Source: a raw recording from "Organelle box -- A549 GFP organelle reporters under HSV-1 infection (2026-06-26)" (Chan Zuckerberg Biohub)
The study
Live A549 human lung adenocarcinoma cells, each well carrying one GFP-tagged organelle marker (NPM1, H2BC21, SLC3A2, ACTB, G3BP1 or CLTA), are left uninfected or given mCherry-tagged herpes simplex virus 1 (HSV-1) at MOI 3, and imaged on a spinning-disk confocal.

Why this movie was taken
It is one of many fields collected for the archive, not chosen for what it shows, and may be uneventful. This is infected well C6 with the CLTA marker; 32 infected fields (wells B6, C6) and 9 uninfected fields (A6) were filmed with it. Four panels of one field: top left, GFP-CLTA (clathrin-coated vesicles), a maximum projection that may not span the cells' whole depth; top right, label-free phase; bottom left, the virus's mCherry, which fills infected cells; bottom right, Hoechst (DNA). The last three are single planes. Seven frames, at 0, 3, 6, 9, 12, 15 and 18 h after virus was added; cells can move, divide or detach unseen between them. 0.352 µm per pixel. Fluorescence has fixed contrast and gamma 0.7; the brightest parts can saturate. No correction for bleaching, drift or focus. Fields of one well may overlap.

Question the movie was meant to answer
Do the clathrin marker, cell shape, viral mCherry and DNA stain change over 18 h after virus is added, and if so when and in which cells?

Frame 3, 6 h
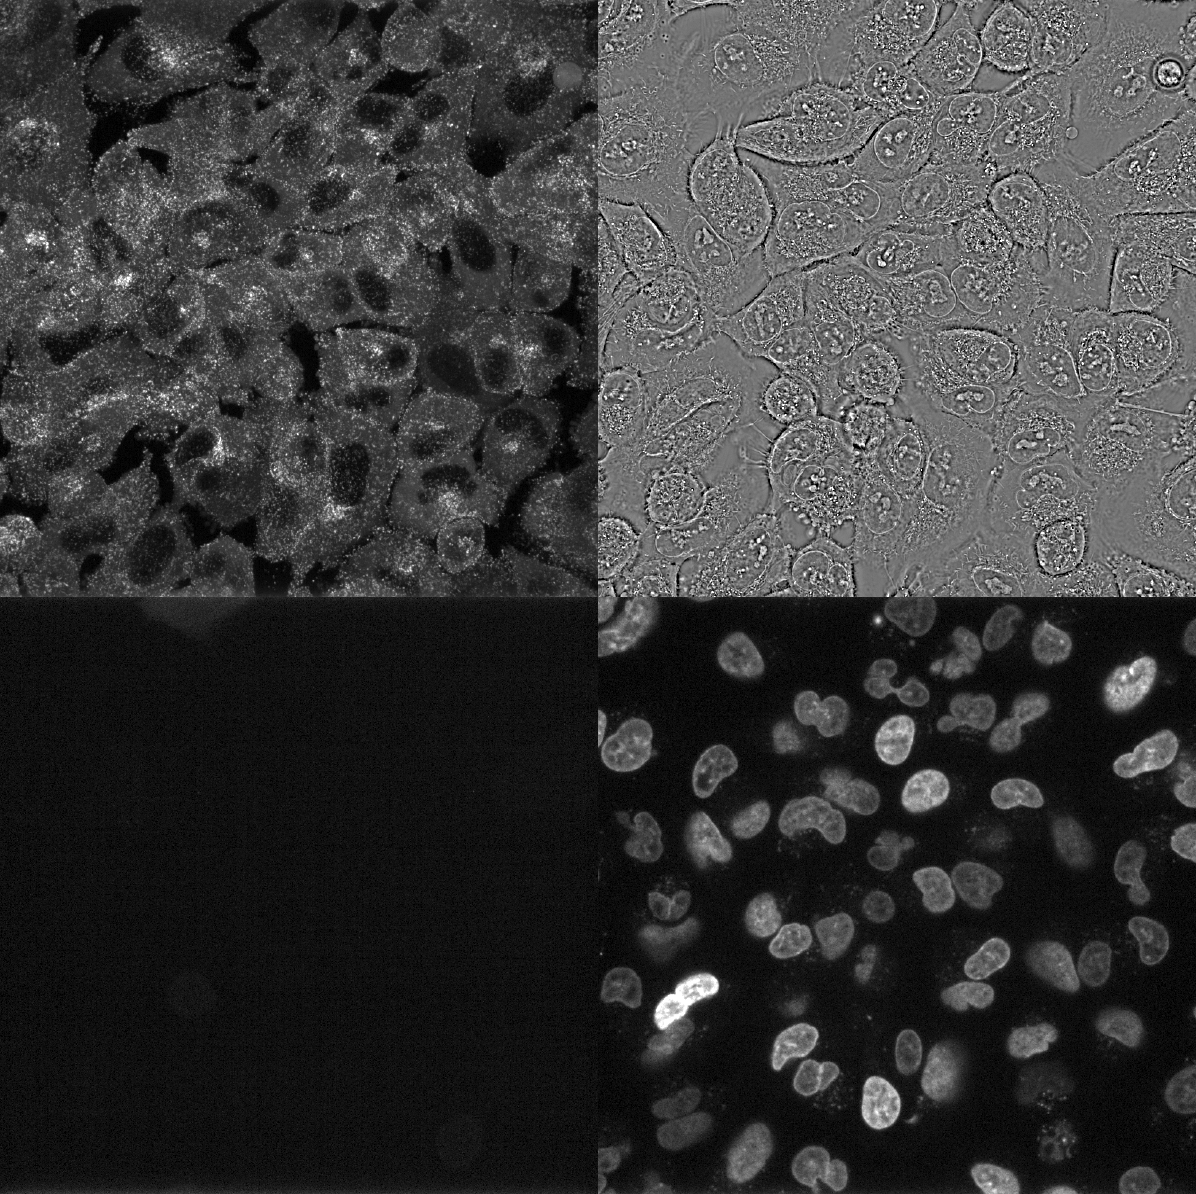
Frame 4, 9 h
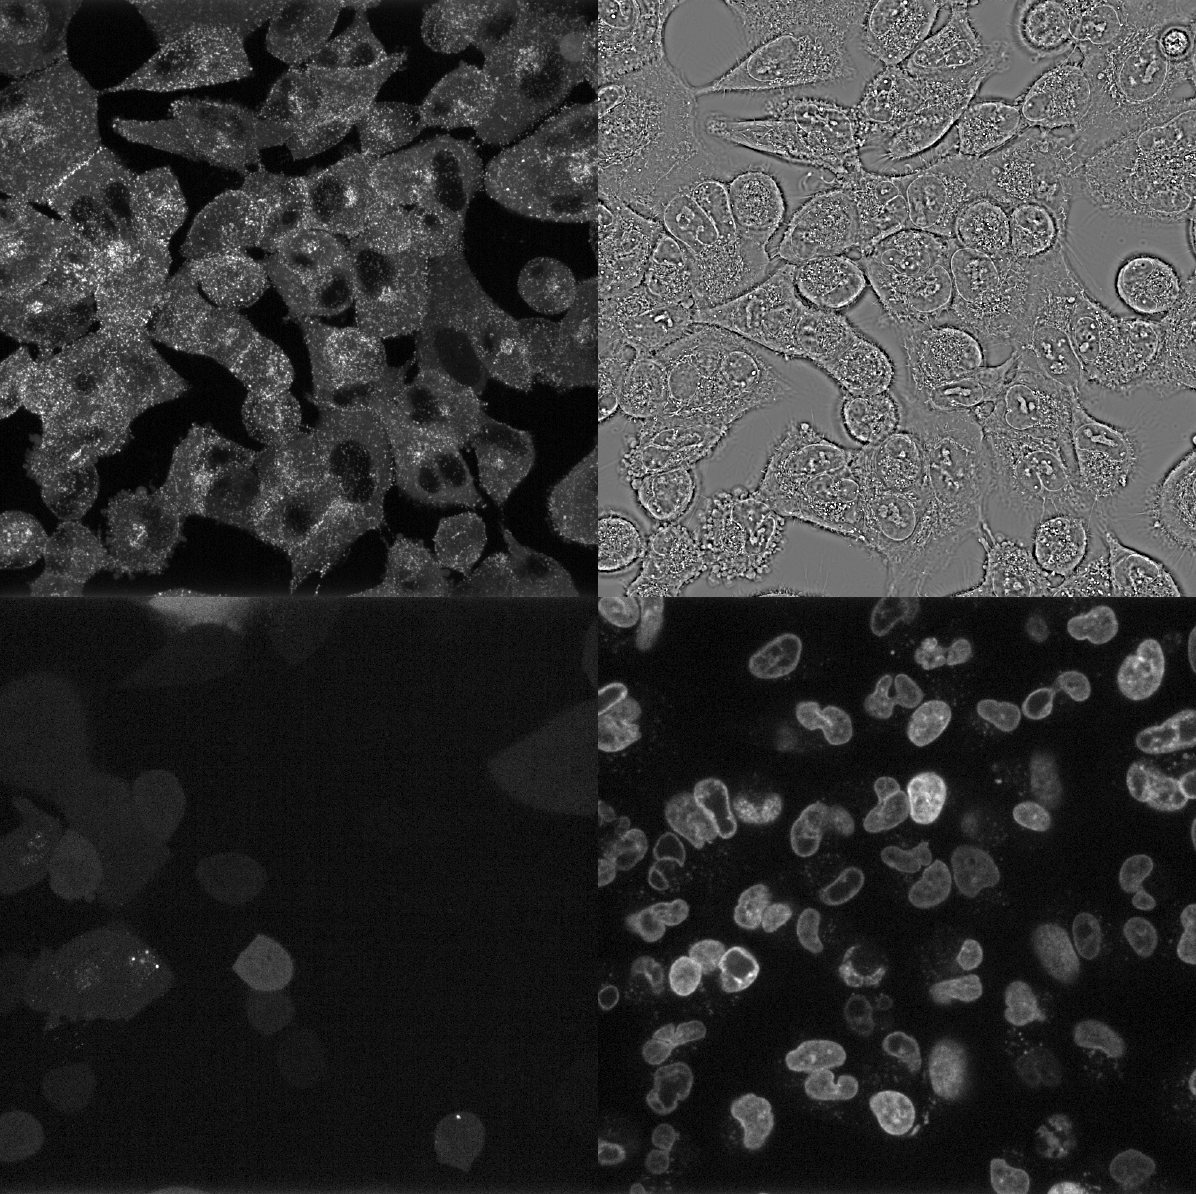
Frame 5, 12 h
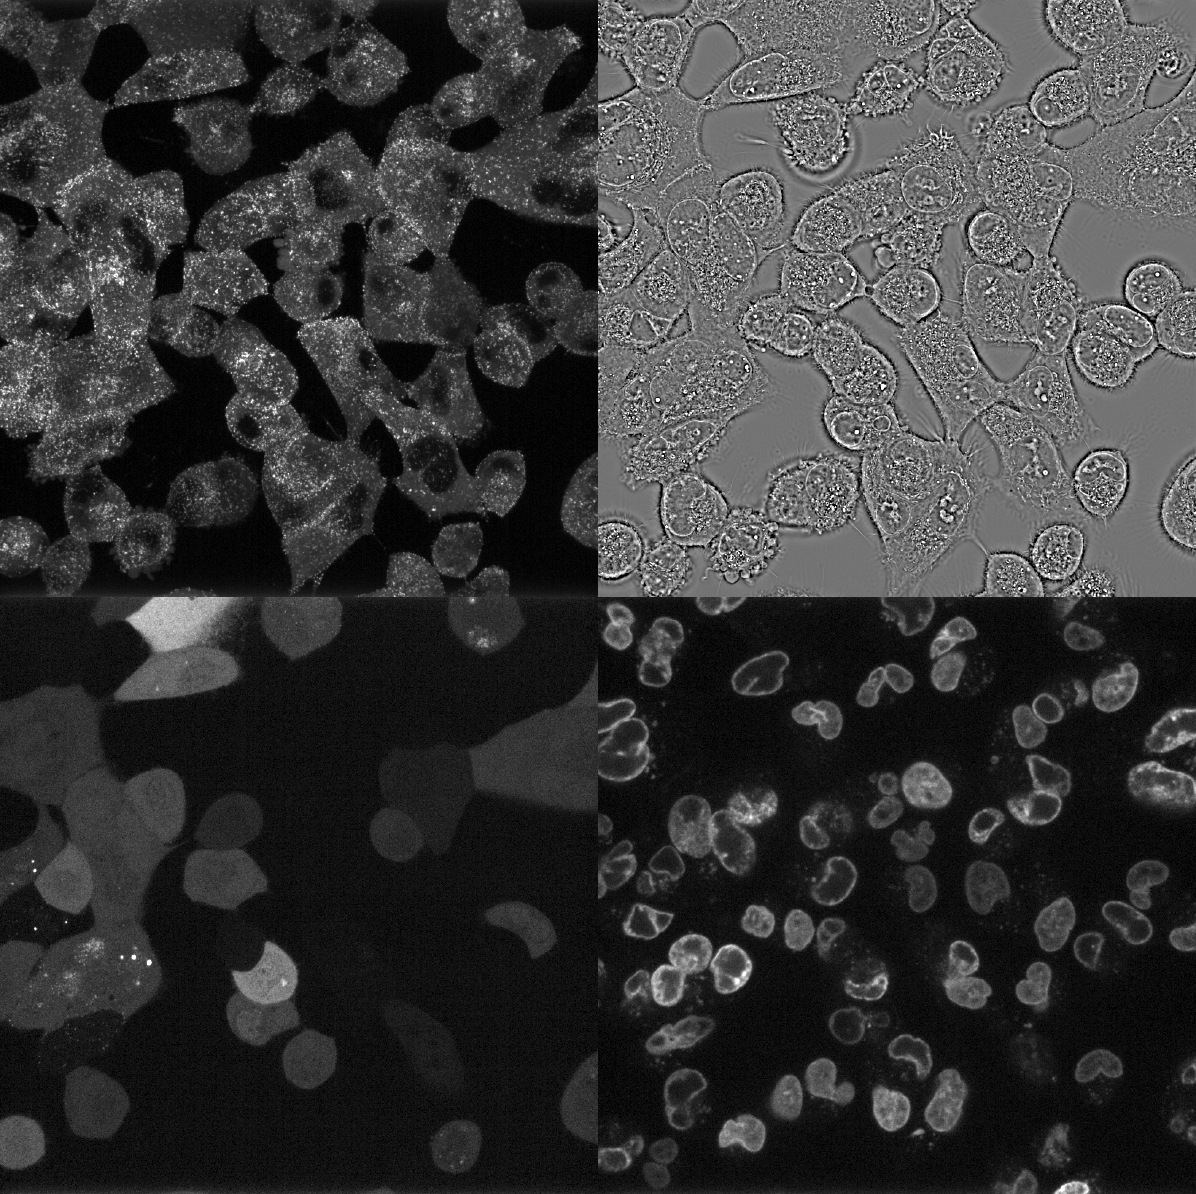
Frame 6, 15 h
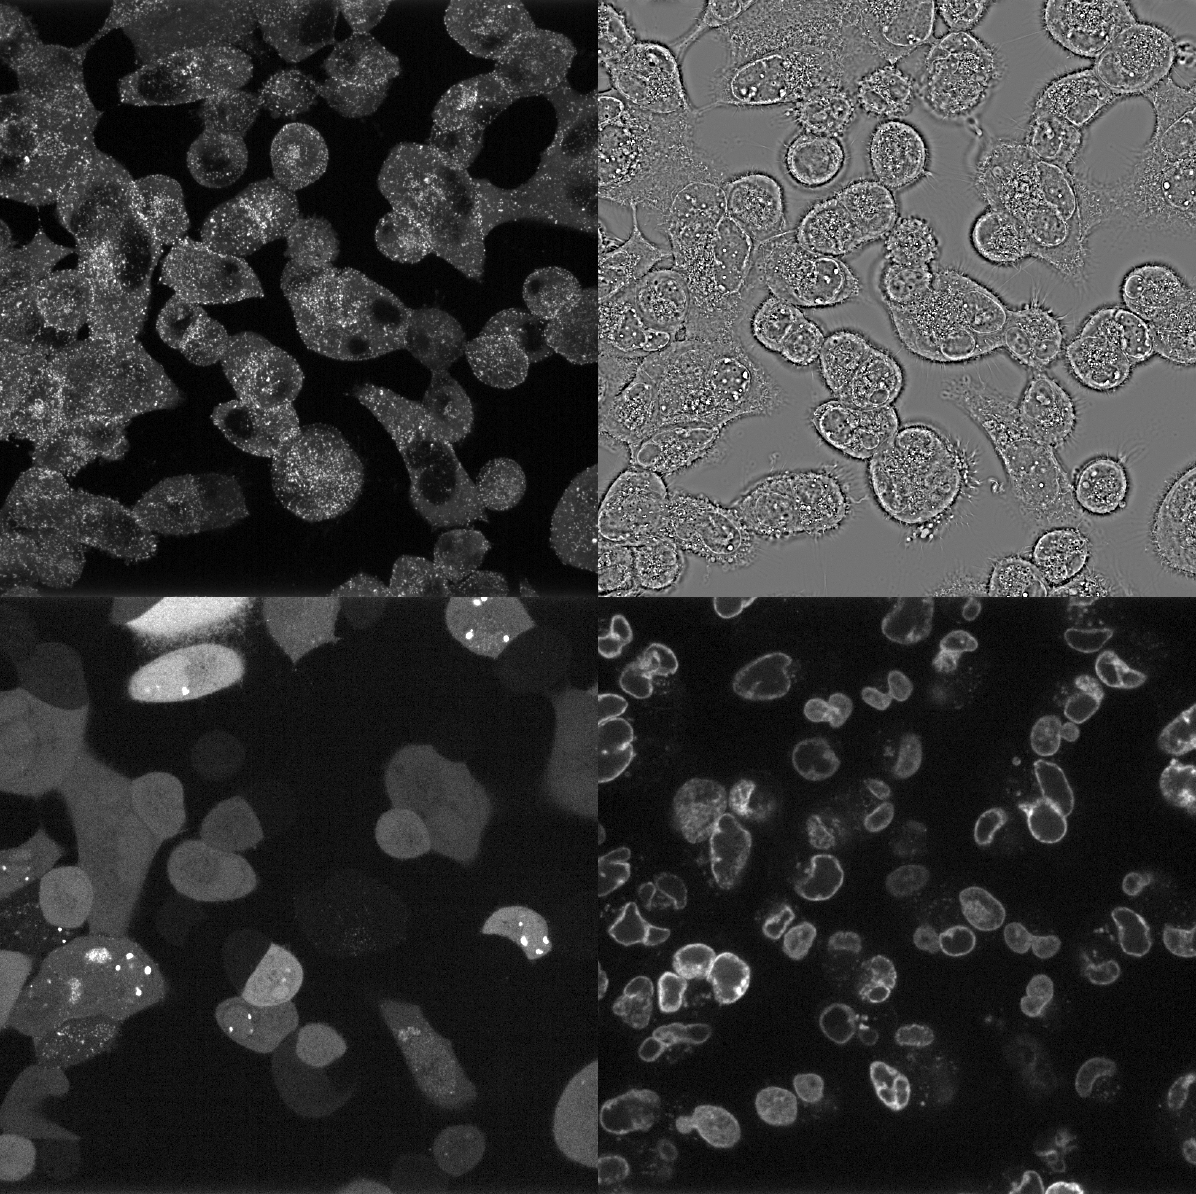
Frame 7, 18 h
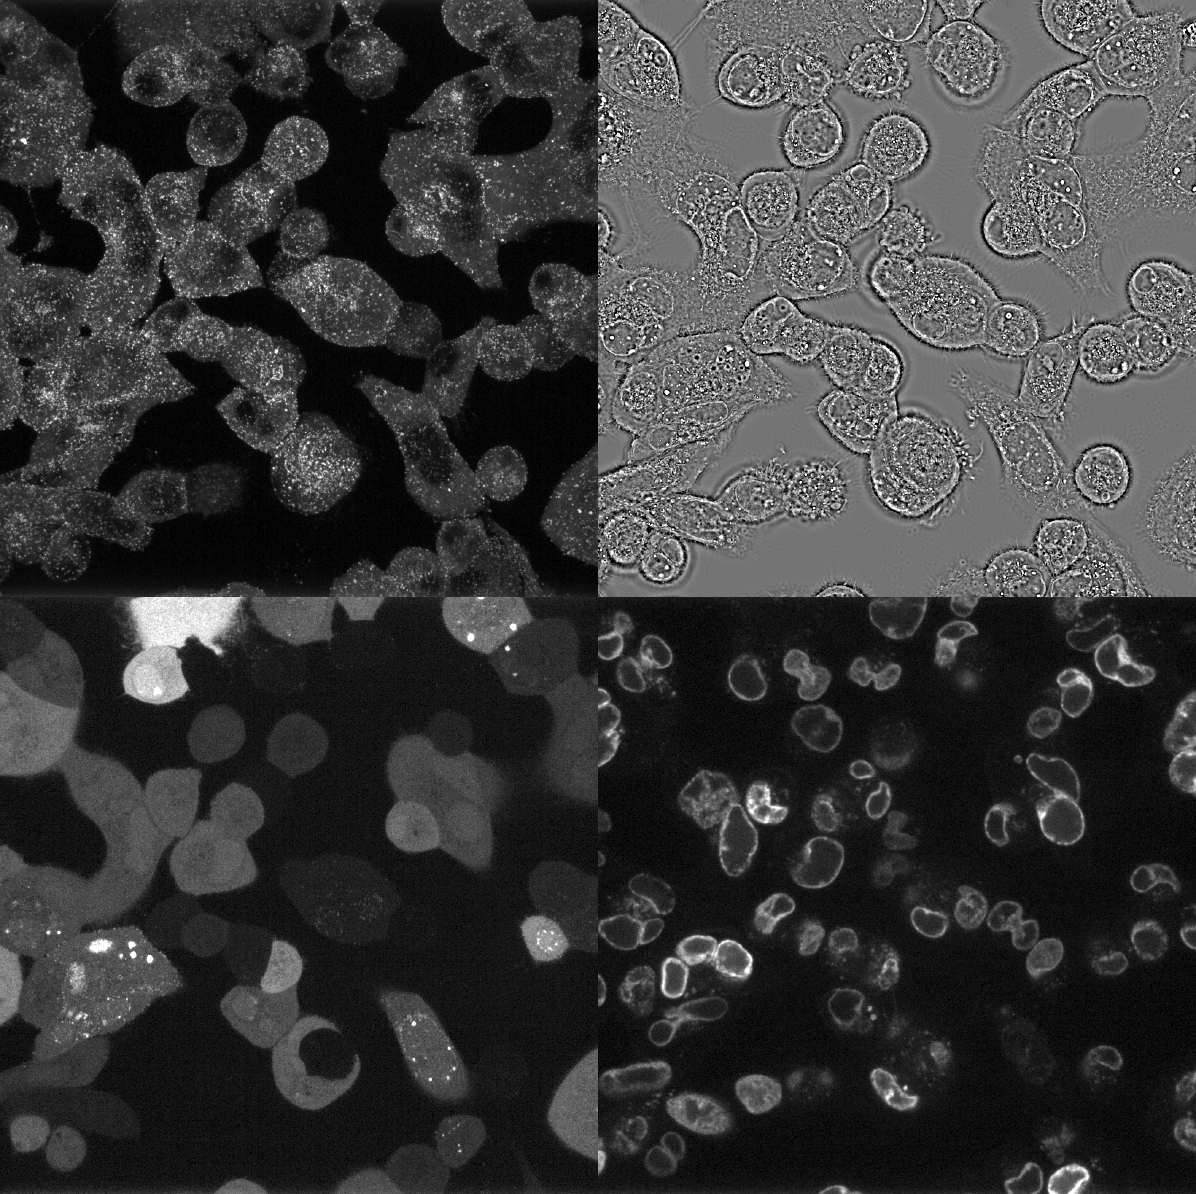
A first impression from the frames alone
One infected cell may enclose a neighbour: an mCherry crescent forms around a dark, DNA-containing round region. Frames: at 12 h a small mCherry-positive cell lies on a negative spread pair. At 15 h all share one rounded phase outline. At 18 h a newly bright crescent, about four times brighter than at 15 h, curves around a round region almost without mCherry that holds faint, uneven Hoechst, with nested outlines in phase. The small bright cell is no longer separate. Established: detached epithelial cells can invade one another (entosis), and HSV-1 glycoproteins can fuse cells. Inference: a contracting infected cell has engulfed or been invaded by an mCherry-poor neighbour, which could be a contact-based route of virus transfer. Sharing of the small cell's mCherry after fusion is a competing reading. Simple stacking also remains possible because mCherry is a single plane.

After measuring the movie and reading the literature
Dark cell nestled in an infected cell's cup
In one contracting knot of three herpes-infected lung cells, a dim cell sits in a cup formed by brighter infected cytoplasm, but in the single plane imaged the cup stays open on one side, so the movie does not show one cell swallowing another.

The test that would decide this, a z-stack of mCherry, DNA or membrane, cannot be run on these data. What follows concerns one knot of cells in one movie.

HSV-1 makes A549 cells round up and pull together. At 9 and 12 h the knot has three nuclei: a small cell (A) that becomes mCherry-positive, and two spread cells (B, C) still at background. At 15 h they share one rounded outline: A bright at the top, B a dim crescent below, and C, with clathrin signal but almost no mCherry, in a notch in B's right side. At 18 h the crescent is bright and curves round a dark disc 18 µm across with a blurred nucleus.

The picture is real; drift, saturation and an empty gap are rejected. The reading is not supported. The cup was already there at 15 h. At 18 h it is open: over 60 to 95 degrees, at every threshold tried, a line from the dark cell's centre reaches the outside without meeting mCherry. 'Open' holds only for the plane imaged, and a single plane can make a stacked cell look like a hole.

Two measurements go against me. The opening narrowed between 15 h (about 90 to 180 degrees) and 18 h, as it would if engulfment were advancing, although cell A forms part of the earlier ring. And the 4.4-fold brightening, ordinary across all intervals (median 3.7-fold, 34 regions), is high for 15 to 18 h: only 1 of the 10 other regions exceeded it.

That second point leaves room for fusion of A and B. Their 5:1 difference in mCherry becomes a shallow gradient. No dark border crosses the upper arm, although the border with the neighbouring cell dips by about 20%, and a blurred DNA patch in the arm may be A's nucleus. Yet pooled signal would give only half the final brightness, an 18% dip does occur elsewhere in the crescent, and fusion is described as rare in HSV-1 infection. Cause and mechanism remain untested.

Dim cells in bays of brighter infected cells recur in 3 of 3 other infected movies, but a crescent this clean in none. The 2 uninfected movies cannot test it, having no mCherry and no rounded clusters.

The nearest work opened, entosis in adherent cancer cells, shows a round inner cell and a curved peripheral host nucleus, with enclosure proven by electron microscopy. Nothing new is established beyond it. I give cell-in-cell, partial or complete, about 15%, and a virus-associated form about 12%. The archive's full GFP and phase stacks of this knot are the cheapest next test.

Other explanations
1. Cell-in-cell (entosis-like invasion or engulfment), under way or complete: about 15% (complete: below 10%). For: round inner cell, nested phase outlines, peripheral curved host nucleus, wrap increasing between 15 and 18 h. Against: still open in the only mCherry plane, no enclosing membrane seen, cup already present at 15 h.

2. Fusion of A and B around C: about 35%, compatible with the best explanation. For: 5:1 mCherry (51.7 and 10.3) becomes a gradient of about 55 to 46; no dark border across the upper arm while the true border with the neighbour dips by about 20%; possible A nucleus in that arm; B's rise is high for its interval. Against: pooling in-plane signal at 15 h gives only about 22 units, so synthesis must still double; A may have left the plane; one 18% dip does exist in the crescent, at a small dark spot beside B's nucleus, not across the arm. No membrane marker, so untested.

3. The dark region is A after losing its mCherry: about 8%. For: similar place and size. Against: dark cell C was already there; a probable A nucleus is elsewhere.

4. Vertical stacking of C above or below the crescent cell: about 25%, overlapping the best explanation. The 2.3-unit plateau is usual for dim cells near bright ones and decides nothing.

5. Drift, saturation or an empty gap: rejected.

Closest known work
Nearest opened: PMC5624876 (in part), entosis in adherent A431 and MCF7 cells. Same: round inner cell, host nucleus curved and pushed to the periphery. Differs: uninfected; enclosure proven by electron microscopy; 1.5 to 2% of cells. What is left as new: nothing established; only an unproven possibility that a similar figure arises in HSV-1-infected A549 cells.
PMC8534218 (opened in part): review of cell-in-cell types; cites Epstein-Barr virus 'in-cell infection' from B cells to epithelial cells (Ni 2015, original not found). Differs: two cell types, another herpesvirus.
PMC5962101 (opened in part): states that cell fusion rarely occurs in HSV-1 infections; syncytial mutants or salubrinal cause it. Bears on the fusion rival.
PMC6570482 and PMC10374626 (abstracts only): HSV-1 infection varies strongly between cells, which fits dim and bright neighbours.
Searches for HSV-1 with entosis or cell-in-cell found no direct match.

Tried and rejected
Ray-based search for dark cells ringed by mCherry in four infected movies. It recovers the target (wrap 0.83 and 0.88), but most other hits border several neighbours, so it gives no cell-in-cell frequency. A check's printout was cut part-way through B6_8; a check covers every movie.
mCherry mass balance as proof of fusion: fails, because one plane is not a cell total and synthesis is large.
Low mCherry in the hole as evidence of stacking or of weak infection: fails; usual for dim cells near bright ones.
Uninfected fields as a negative control: no mCherry, and GFP covers 96 to 99% of the field at 18 h against 59 to 68% in infected fields, so rounded clusters hardly exist to compare.
Not possible here: z-stacks, membrane dye, ROCK inhibition, gB or gD block.
Projection and excerpting: the crescent is in a single mCherry plane, so projection did not make it, but a single plane can turn a cell lying partly above or below another into a 'hole'. GFP is a maximum projection and merges depths, so CLTA puncta over the hole do not prove that C is in that plane. Frames 3 h apart can hide who moved where.

